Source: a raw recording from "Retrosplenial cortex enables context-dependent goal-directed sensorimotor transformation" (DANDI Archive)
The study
Thirsty head-fixed mice lick for water within 1 s of a 3 ms deflection of one whisker, rewarded only while one of two background noises plays. Licking after a 10 ms tone is always rewarded. The authors study how context changes the flow of cortical activity from sensation to movement.

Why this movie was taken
One of many recordings, not chosen for its content; a calcium-insensitive control for the calcium imaging. The marker is GFP (line inferred), so brightness changes reflect blood, movement or stray light, not calcium. One grey panel shows dF/F of the left dorsal cortex through cleared skull: anterior right, lateral up, midline along the bottom. The top right corner is outside the brain and can flicker. Stated pixel size 27.8 µm. 200 frames cover 0 to 29.85 s, 0.15 s each (15 raw frames averaged); lightly smoothed, each pixel's 25th percentile subtracted, -2.6% black to +11.2% white, no haemodynamic, motion or bleaching correction; single cells not resolved. Brown noise, whisker unrewarded. Whisker 2.9 s (lick ~3.7 s, no water); no-stimulus trial 9.9 s (no lick response); tone 17.9 s (lick ~18.3 s, water); whisker 25.4 s (lick ~25.8 s, no water). Other movements are unlisted.

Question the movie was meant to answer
Without a calcium sensor, does brightness change around stimuli, licks or at other times, and where?

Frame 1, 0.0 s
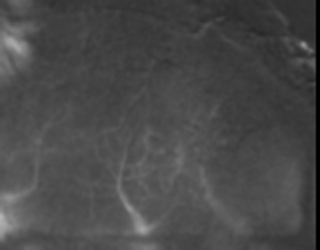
The left dorsal cortex is seen here through cleared skull, with sensory and motor areas working under a shared blood supply. Normally, a whisker deflection drives barrel cortex and then frontal and motor areas before a lick, and active tissue recruits extra blood. In this mouse the cells carry GFP, which does not report calcium. Haemoglobin absorbs both the exciting and the emitted light, so fluorescence falls as blood volume rises and also varies with oxygenation. The recording therefore tests how much blood, movement or stray light alone can mimic activity around whisker, tone and licks.

No stimulus is due until 2.9 s. The large surface veins, converging on the midline where the sagittal sinus runs, stand out several per cent above their own low level, while the tissue between them is only slightly raised. Because static anatomy should largely cancel in dF/F, these veins probably absorb less light now than at other times in the recording, holding less or better-oxygenated blood. They look bright along their length without a matching dark edge, so a sideways shift alone does not explain them. The brain or overlying tissue is displaced all the same, because paired bright and dark edges run along the anterolateral margin; the mouse may already be moving. The bright posterior-lateral patch, streaked with dark lines, may reflect tissue movement or stray light at the window margin; uncorrected bleaching could lift early brightness everywhere.

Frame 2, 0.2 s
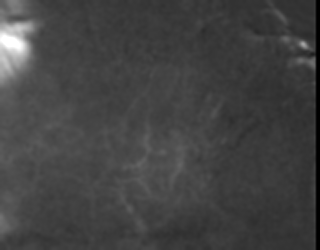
The large draining veins lose most of their excess brightness within one 0.15 s frame, fading almost into the surrounding cortex near the midline. In this interval they probably refill with blood, so haemoglobin absorbs more of the GFP light. That is too fast for activity-driven vessel dilation, which in other cortical work takes roughly half a second or more to build, and no stimulus has come. A pressure swing in the veins from breathing, straining or a body movement fits better.

The paired edges along the anterolateral margin weaken in the same frame, so the brain or overlying tissue also moves back toward its usual position. The finer branching vessels in central cortex stay visible, so the change is selective for the big veins and is not just this displacement. The posterior-lateral patch brightens sharply at the same time, while the cortex beside it does not, suggesting that tissue at the window margin moved or let in stray light, perhaps as an unlisted movement ended. Bleaching cannot explain the abrupt venous drop.

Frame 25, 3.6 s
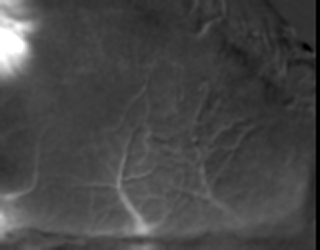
The mouse probably starts to move soon after the whisker deflection, and its large veins begin to lose blood well before the first lick. The cortex is almost still for the first three seconds. At 3.0 s, about 0.1 s after the deflection, barrel cortex shows no distinct focal change, as expected without a calcium sensor; the faint brightening in medial central cortex had already begun by about 1.5 s. By 3.2 s, about 0.3 s after the whisker and half a second before the 3.7 s lick, the posterior-lateral patch brightens, paired bright and dark edges appear on anterior and midline vessels, and the posteromedial vessel lightens. The posterior vein follows from 3.5 s, and by 3.6 s the draining veins stand out down to the midline, while the anterolateral margin and a posterior patch of cortex darken.

Trained mice move the tongue and jaw after a whisker cue, before they lick (PMC8285666), so this is probably lick preparation, perhaps with a startle. Licking and chewing are strong drivers of brain movement in head-fixed mice (PMC12119086), and the paired edges, with a dark band along the midline, show tissue displacement here. Body effort may also squeeze blood from compliant surface veins. In running mice, veins draining to the sagittal sinus likewise lose haemoglobin at movement onset, before arterial blood volume rises (PMC11931294).

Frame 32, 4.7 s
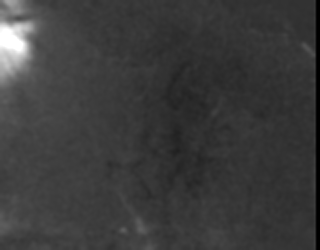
The mouse's lick-related movement peaks and then dies away, and the large draining veins follow it both ways. They keep brightening through the lick, are strongest at 3.9 s, fade by 4.3 s, surge again at 4.5 s and have nearly gone by 4.7 s. Such reversals within 0.15 to 0.3 s fit blood being squeezed out of compliant veins and returning, plus brain displacement, better than vessel dilation. The surges are too widely spaced to be single licks, which mice usually make at 6 to 8 per second; probably they are separate body efforts.

Around the first peak the posterior-lateral patch plunges from bright to dark and becomes a broad shadow with a smooth border, crossing cortex and vessels alike, then recovers by 4.2 s. Tissue or shading shifting at the window margin explains this better than blood. The patch stays bright once the veins calm, so its brightness alone does not mark movement, as I earlier implied.

Central cortex is now slightly darker, with faint dark vessels. Rising blood volume after whisker and lick could explain this, but one frame cannot establish it.

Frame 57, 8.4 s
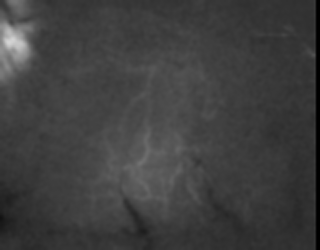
The cortex now shows a slow blood response, separate from the earlier fast movement signal. From 4.8 s a branching, looping vessel network in central cortex darkens together with the tissue around it, and it is deepest at 5.1 to 5.3 s. These are probably surface arteries dilating, since their loops resemble arterial anastomoses and the large draining veins do not share the change. The onset, nearly 2 s after the whisker and about 1 s after the lick, fits vessel dilation. In running mice, arterial blood volume also rises after the early venous loss (PMC11931294). This supports the rising blood volume suspected at 4.7 s. It spans much of central cortex, so movement or arousal is as likely a driver as whisker input.

The arteries then relax: dark contrast fades by 5.8 s and is gone by about 6.2 s, and the same branches become brighter than the tissue through 7.8 to 8.4 s, probably as they narrow. They end only a little above their contrast before the whisker, so much of this may be a return to resting calibre. Meanwhile the draining veins near the midline darken, the posterior one from about 6 s and an anterior one more clearly by 8.4 s, suggesting later venous filling or lower oxygenation, though residual displacement could contribute. No new stimulus occurred, so GFP brightness here outlasts the lick by seconds.

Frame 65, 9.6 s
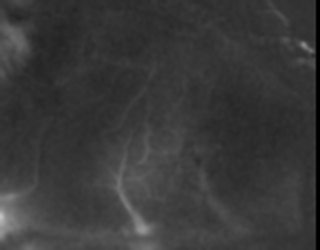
The mouse probably makes an unlisted movement, and its draining veins lose blood with no stimulus or listed lick nearby. Until 9.0 s the system is quiet: the veins stay dark, as if well filled, while the central arteries remain brighter than the tissue and gradually fade. By 9.2 s the dark veins have almost vanished and a vessel at the anterolateral margin lights up. By 9.4 s the posterior vein has flipped to bright, along with a posteromedial vessel and the tissue around it near the midline.

At 9.4 s lateral vessels show paired bright and dark edges, so the brain also shifted. By 9.6 s those edges have largely gone, yet the posterior vein stays bright and the anterior one brightens, which favours blood being squeezed out over displacement alone. Anterior and lateral cortex darken, perhaps from tilt or altered blood volume. This begins at least 0.5 s before the 9.9 s no-stimulus trial, so it would contaminate that trial's baseline.

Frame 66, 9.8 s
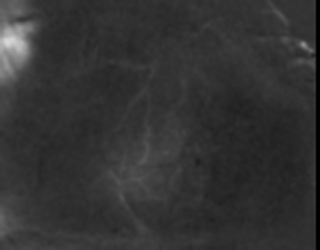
The draining veins probably refill as the unlisted movement eases, just before the 9.9 s no-stimulus trial. In a single 0.15 s frame the posterior vein loses most of its brightness and is left as a thin line toward the midline. The anterior vein and the posteromedial vessel almost vanish. Returning blood would absorb more GFP light, and this reversal is too fast for active vessel dilation. The thin line could be a vein edge exposed by residual displacement.

The finer central arteries and the tissue around them stay slightly bright, and anterior cortex stays dark, so not everything resets with the veins.

The posterior-lateral patch brightens sharply as the veins fade, the same pairing as at 0.2 s and the inverse of the 3.9 s peak. The tissue there probably settles back under the window margin, so the 0.2 s change more likely marked a movement ending than one under way. The no-stimulus trial thus starts from a still-changing baseline.

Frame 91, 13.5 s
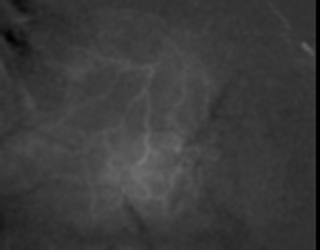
The cortex runs through another slow blood cycle although the 9.9 s trial brought no stimulus and no lick. The tissue dims from 9.4 s into the trial, and by 10.7 s the central arteries have lost nearly all their bright contrast, probably a mild dilation about 1.4 s after the 9.3 s movement and much weaker than the dark network at 5.3 s. Tissue then brightens, clearest anterolaterally by 10.9 s. The arterial branches follow from about 11.3 s and stand out strongly by 12.9 s, which fits narrowing and less absorbing blood.

As the arteries brighten, one oblique vessel crossing from central toward anterolateral cortex darkens, clearest at 12.3 to 12.9 s and fading by 13.5 s. It is not the anterior vein that drains to the midline, and it runs across the arterial branches, so it may be a separate surface vein or a meningeal one, filling or holding less oxygen. The midline-draining veins darken only slightly, unlike the strong darkening at 7.8 to 8.4 s. This cycle could be a delayed movement response or spontaneous vasomotion.

The posterior-lateral patch slides from bright to dark over about 2.5 s without a fast venous surge. Settling after a movement, as I proposed at 9.8 s, therefore cannot explain all its changes; slow tissue drift or altered posture may contribute.

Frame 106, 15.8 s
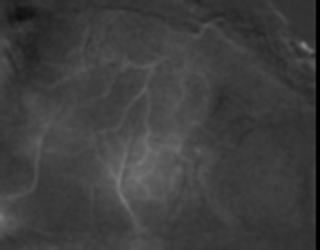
The mouse probably makes another unlisted movement, breaking about two seconds of relative vascular calm. Through 15.3 s the central arteries stay brighter than the tissue, strongest near 14.3 s, then dim slightly, consistent with sustained narrowing and only a partial relaxation. The posterior vein's slight dark contrast waxes and wanes.

The veins begin to lighten at 15.6 s, as the posterior-lateral patch darkens further. By 15.8 s the posterior vein and posteromedial vessel are bright along their length, together with tissue near the midline, as at 9.4 to 9.6 s. The anterior vein that drains to the midline lightens more faintly, so emptying may be uneven. Blood squeezed from these compliant veins fits best, but dark and bright edges along the anterolateral margin show that the brain or overlying tissue also shifts. The oblique anterolateral vessel that darkened near 12.8 s stays dark and does not join the venous change. The arteries keep most of their contrast, so this fast change is not a dilation.

This precedes the tone by about 2 s. If a dilation follows after 1 to 2.4 s, as after earlier movements, it could overlap the tone response.

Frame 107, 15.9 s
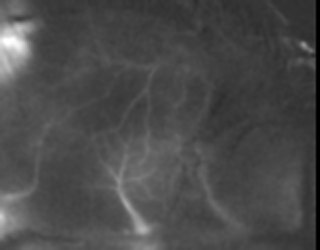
The draining veins probably continue to empty as the unlisted movement develops, now along more of their drainage. The posterior vein brightens about threefold, most strongly where it widens toward the midline, and its small tributaries stand out. The anterior vein, only faintly light one frame ago, now shows bright all the way to the midline, while the oblique vessel lateral to it stays dark. Meanwhile the bright and dark edges at the anterolateral margin largely disappear, so the brain or overlying tissue has partly shifted back while the veins stay bright. As at 9.6 s, that favours lost venous blood over displacement alone, although a dark line near the posterior midline suggests some offset remains.

The posterior-lateral patch flips from dark to very bright within 0.15 s, this time with the veins bright. This weakens my 9.8 s link between patch brightening and veins refilling: the patch probably follows local tissue position or stray light at the window margin. The central arteries fade only slightly, too little and too soon to call a dilation.

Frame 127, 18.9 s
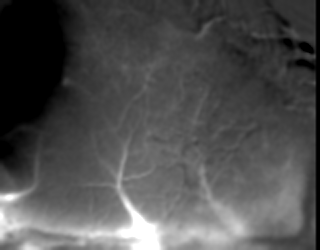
The mouse probably starts moving as soon as the tone sounds, then licks and drinks, and this movement empties the draining veins and shifts the brain. After the unlisted movement the veins refill by 16.4 s. Central cortex dims briefly at 17.0 s and loses most arterial contrast, then recovers by 17.4 s. This fits the dilation I anticipated, but it is weak and has passed before the tone.

At 18.0 to 18.2 s, within about 0.3 s of the tone and before the 18.3 s lick, the posteromedial vessel lightens, the posterior-lateral patch jumps and paired edges appear on anterior vessels. In other mice, tones trigger whisking and a small body twitch within about 0.1 s (PMC13326863), so a reflex or lick preparation probably acts before the tongue is detected. The posterior vein then brightens steeply, and by 18.9 s it and the tissue around the sagittal sinus exceed the display range. Squeezed venous blood still fits, but the edges show displacement too, and the general brightening could include stray light.

The posterior-lateral patch flips from very bright to below the display floor, spreading over a large smooth area that ignores vessel territories, about as large as the shadow near 3.9 s. Shading or tissue pulled at the window margin, perhaps by jaw muscle, is likelier than blood. No calcium signal is needed for any of this.

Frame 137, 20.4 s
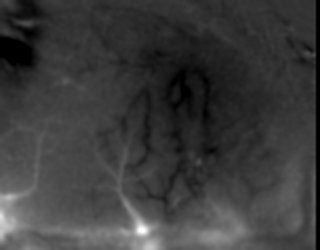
The arteries now dilate strongly while the movement of drinking is easing. Anterolateral loops, near tongue and jaw sensory cortex, emerge first at about 19.6 to 19.8 s, 1.9 s after the tone and 1.5 s after the lick. The central branches that were darkest at 5.3 s follow, the whole network is distinct by 20.0 s, and it is darkest at 20.4 s. Surrounding tissue darkens too, most toward anterolateral cortex, as added haemoglobin absorbs GFP light. The paired vessel edges seen through 19.6 s have largely gone by 20.4 s, so displacement does not explain the loops.

No whisker was deflected here, so this network does not need whisker input. Licking, body movement, arousal or reward are likelier drivers, which also weakens the case for whisker input at 5.3 s.

The draining veins act separately. They stay bright, dip at 20.0 s, rebound at 20.1 s and then thin, with the anterior vein nearly lost, probably refilling unevenly between body efforts. The posterior-lateral shadow retracts erratically, still suggesting movement at the window margin.

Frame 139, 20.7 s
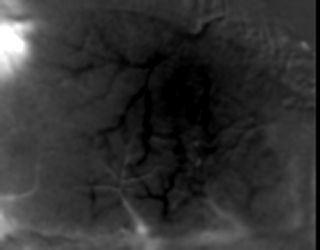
The cortical arteries keep dilating, and the response now takes in much more of the arterial tree. Over two successive frames the central loops thicken and darken, the lateral trunk joining them emerges, and branches appear toward posterior-lateral cortex and beside the posterior vein. This layout suggests middle cerebral artery branches feeding anastomoses. Tissue between the anterolateral loops falls to the display floor, probably as smaller vessels also fill. The dilation had therefore not peaked at 20.4 s; it is still growing 2.4 s after the lick.

The draining veins stay brighter than the tissue but lose intensity, as does the midline, consistent with gradual refilling and added absorption around them.

The mouse probably also shifts at 20.6 s: the posterior-lateral patch flips from dark to very bright in one frame, and paired edges appear along the lateral and anterolateral margins. The central arteries darken progressively without matching bright edges, so displacement alone cannot explain them.

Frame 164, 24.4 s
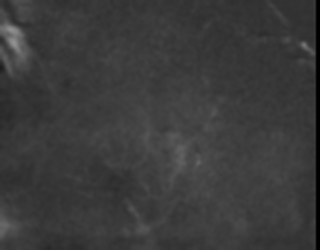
The arterial dilation passes its peak and ends, but not everywhere at once. At 20.7 s the darkest tissue lies among the anterolateral loops. By 21.9 s these have partly recovered, while medial central cortex has filled to near the display floor. Between 22.2 and 22.8 s lateral cortex swings from dark to slightly bright while medial branches stay clearly dark, and these last until about 23.2 s; only a faint medial shadow remains by 23.9 s. Blood volume therefore peaks about 1 s later toward the midline, perhaps because dilation spreads along connected arteries, or because orofacial and then limb or trunk areas are recruited. The longer course than at 5.3 s fits more prolonged movement during drinking, though reward or arousal could contribute.

The draining veins and midline surge bright once more at 21.5 s, probably another body effort laid over the dilation, then lose their brightness by 22.5 s, probably refilling. The posterior vein faintly brightens again by 23.9 s as the posterior-lateral patch collapses to streaks, suggesting a small shift. By 24.4 s some medial arterial branches are slightly bright, probably narrowing again, so the 25.4 s whisker trial approaches with a quieter but not fully settled baseline.

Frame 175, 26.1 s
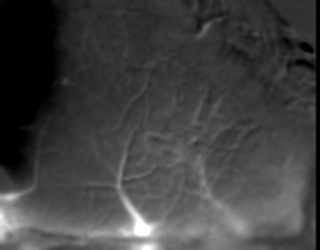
The mouse responds to the whisker with an unrewarded lick, and the accompanying movement probably empties the draining veins and shifts the brain again. Until 25.2 s the system is calm, with central arteries slightly brighter than tissue, consistent with continued narrowing. At 25.5 s, about 0.1 s after the deflection, barrel cortex shows no distinct focal change, but the posterior-lateral patch jumps and the posterior and posteromedial veins begin to brighten. This precedes the 25.8 s lick, as the first changes did after the earlier whisker and the tone, so jaw, tongue or body muscles probably act before the tongue is detected, perhaps partly as a startle.

By 26.1 s the posterior vein exceeds the display range near the midline. Its solid brightness favours lost blood, whereas paired edges on central and anterolateral vessels show displacement.

The patch then collapses into a broad shadow crossing vessel territories, as at 18.9 s. No water came here, nor when the same shadow appeared near 3.9 s, so it does not require drinking; licking or a posture change may suffice. It is too early to judge arterial dilation.

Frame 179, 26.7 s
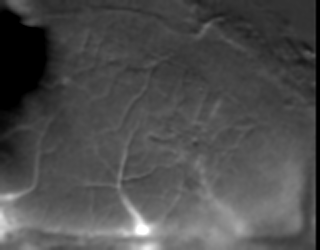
The mouse probably holds its body effort after the unrewarded lick, so the draining veins stay emptied while the brain shifts beneath them. The posterior vein remains brightest where it meets the sinus, and the posteromedial vessel stays bright too. Between 26.3 and 26.4 s, a long bright-dark edge replaces the stripes along the anterolateral margin, and paired edges sharpen on lateral and posterior-lateral vessels. By 26.7 s these edges have softened while the veins are still bright, so displacement alone again fails to explain the veins.

The posterior-lateral shadow retracts unevenly, and vessel branches reappear intact from beneath its smooth border. Shading or tissue at the window margin therefore remains likelier than a change in cortical blood.

The arteries show no clear dilation 0.9 s after the lick and 1.3 s after the whisker: dark central segments have bright partners, and surrounding cortex brightens rather than darkening. The earlier dilations became clear about 1 s after the first lick and 1.5 s after the tone lick, in both cases just under 2 s after the stimulus, so their absence now fits that delay.

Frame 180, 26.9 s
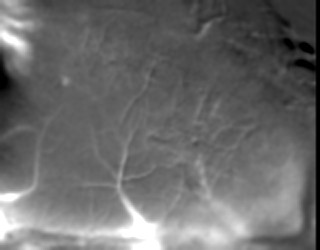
The mouse probably renews its body effort rather than merely holding it, as I suggested at 26.7 s, and its veins empty further within about 0.15 s. The posterior vein exceeds the display range over a longer stretch near the sinus, the posteromedial vessel brightens, and a fine tributary appears beside the posterior vein. The rest of the cortex brightens too, by 1 to 1.6% in a single frame from whisker to motor areas and by about 3% along the midline. That is one of the largest cortex-wide jumps of the recording. Small vessels everywhere may lose blood as intracranial pressure rises, though tilt, focus or added stray light could contribute.

The dark edges along the lateral margin and on the lateral vessels weaken as the veins brighten, so displacement alone again fits poorly. The brain or overlying tissue still shifts, because new dark spots appear at the anterolateral margin.

The posterior-lateral shadow retracts sharply and bright streaks replace part of it, too fast for cortical blood flow and consistent with tissue or shading moving at the window edge.

The central arteries still show no clear dilation about 1 s after the lick. The cortex-wide brightening could mask a weak one.

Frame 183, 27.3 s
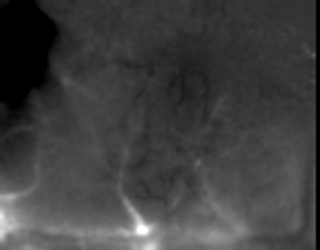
The central arteries now begin to dilate, about 1.9 s after the whisker and 1.5 s after the unrewarded lick, within the delay seen in the earlier trials. The delay from the stimulus has now been nearly the same three times, while the delay from the lick has varied, so the response may be timed by the first movement or arousal rather than by the detected lick. Around 27.0 s the arteries show little contrast. By 27.2 s medial branches darken beside the posterior vein, and by 27.3 s the anterolateral loops are dark too. The paired edges that return at 27.2 s have largely gone by 27.3 s, so displacement does not explain the loops. Surrounding cortex darkens as well, probably from rising blood volume, although reduced stray light could add to this. Medial and anterolateral branches start nearly together, so the late medial peak after the tone need not mean that dilation spreads from lateral to medial cortex.

The draining veins dim and narrow toward the sinus, probably refilling as the effort eases. The posterior-lateral shadow grows, retracts and regrows, larger when vessel edges are weak, so the brain or overlying tissue probably still rocks between positions. Such movement continues even as the slower blood response starts.

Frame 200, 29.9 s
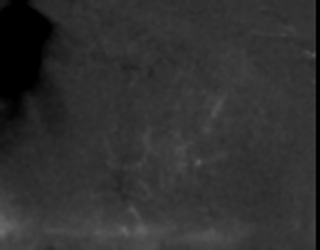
The central arteries complete a strong but brief dilation, then narrow again. By 27.8 s the lateral trunk, anterolateral loops and medial branches are all dark, and they remain so at 28.2 s, about 2.4 s after the lick. The anterolateral loops fade first, largely gone by 28.5 s. The lateral trunk is still faintly dark at 28.9 s, when most medial branches have faded, so recovery is not simply lateral to medial, as my 24.4 s note suggested. By 29.9 s some medial branches are slightly bright, probably narrowed.

This network resembles the one after the tone but clears sooner. No water came, so drinking is not required; it probably prolonged the earlier response through longer movement, though reward could contribute.

The draining veins and midline brighten once more at 27.6 to 27.8 s, probably a last body effort over the dilated arteries, and then lose their brightness in steps. The posterior vein's upper course turns slightly dark by 29.4 s, consistent with refilling. Without a calcium sensor, then, each whisker or tone was followed within about 0.3 s by displacement and the first venous change, before the lick was detected, and about 1.8 to 1.9 s after the stimulus by arterial darkening over much of central cortex.

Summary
Neurons, blood vessels and body movement share this cortical window. GFP ignores calcium, but haemoglobin absorbs its light, so blood and displacement alter brightness. Two vascular patterns recur; I inferred vessel identity from shape and timing.

First, draining veins brighten within a few frames, often with paired vessel edges elsewhere. This begins 0.1 to 0.3 s after each whisker or tone, 0.3 to 0.5 s before the detected lick, and continues through licking (3.2 to 4.5 s, 18.0 to 21.5 s, 25.5 to about 28 s, in surges). It also occurs with probable unlisted movements (9.2 to 9.6 s, 15.6 to 16.1 s; perhaps 0.0 s). Body effort probably squeezes blood from these compliant veins while shifting the brain. In running mice, such veins also lose haemoglobin before arterial volume rises (PMC11931294).

Second, branching arteries and surrounding cortex darken, probably as the arteries dilate: from 4.7 to about 6 s, 19.8 to 23.2 s, and 27.2 to about 28.9 s. Onset came 1.8 to 1.9 s after every stimulus, but 1.0 to 1.5 s after the licks. Arteries later brighten (7.8 to 8.4 s, 11.3 to 15.3 s), probably as they narrow or return to rest. The posterior-lateral margin changes erratically, throws a broad shadow around each lick, and is still dark at 29.9 s.

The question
Yes: brightness changes substantially without a calcium sensor. Around stimuli and licks, change is fast in the draining veins, midline and window margins (3.9, 18.9, 26.1 s), then slower over central arteries and cortex (5.3, 20.7, 27.8 s). One fast step brightened the whole visible cortex by over 1% (26.9 s). Similar venous changes occur away from listed events (9.6, 15.9 s), and the 9.9 s no-stimulus trial began on a moving baseline. Barrel cortex showed no distinct focal change just after either whisker deflection (3.0, 25.5 s).

The movie answers clearly whether and where, but only partly why. Every stimulus here was followed by a lick, so stimulus and movement effects cannot be separated, and blood, displacement and stray light overlap. In another recording from this mouse, veins and midline also brightened within 0.5 s of a whisker that drew no lick, so a lick may not be needed. That recording has many similar unlisted surges, so coincidence is possible. This is mainly one recording.

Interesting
1. Surface veins may report body effort before licking. Displacement or venous brightening preceded the detected lick in all three trials, and veins brightened at 9.3 and 15.8 s without one. Tones can trigger a small body twitch within about 0.1 s (PMC13326863), and whisker-trained mice move tongue and jaw before licking (PMC8285666). Confidence is moderate for blood expulsion, since veins stayed bright after edges faded. Test with body video, abdominal muscle recording, an absorption channel and motion tracking.

2. Arterial dilation may be timed by the first movement or arousal and prolonged by continued movement. Its onset followed the stimulus more consistently than the lick. It lasted longest after drinking, was briefer after the unrewarded licks, and was weak after unlisted movements (10.7, 17.0 s). Confidence is low to moderate, because there are three trials, lick times are approximate, and reward and arousal also differ. Test by comparing rewarded, unrewarded and absent licks, with pupil and body tracking and two-photon diameter measurements.

3. Arteries may narrow below their usual calibre during quiet periods, as at 11.3 to 15.3 s and perhaps 7.8 to 8.4 s. This could be rebound constriction or spontaneous vasomotion. Different veins darkened in the two periods: the midline-draining veins in the earlier one, an oblique anterolateral vessel in the later. Confidence is low, because arterial contrast only modestly exceeds its level before the first whisker, and the per-pixel baseline depends on the whole recording. Test with long stimulus-free recordings, measuring diameters and haemoglobin oxygenation directly.

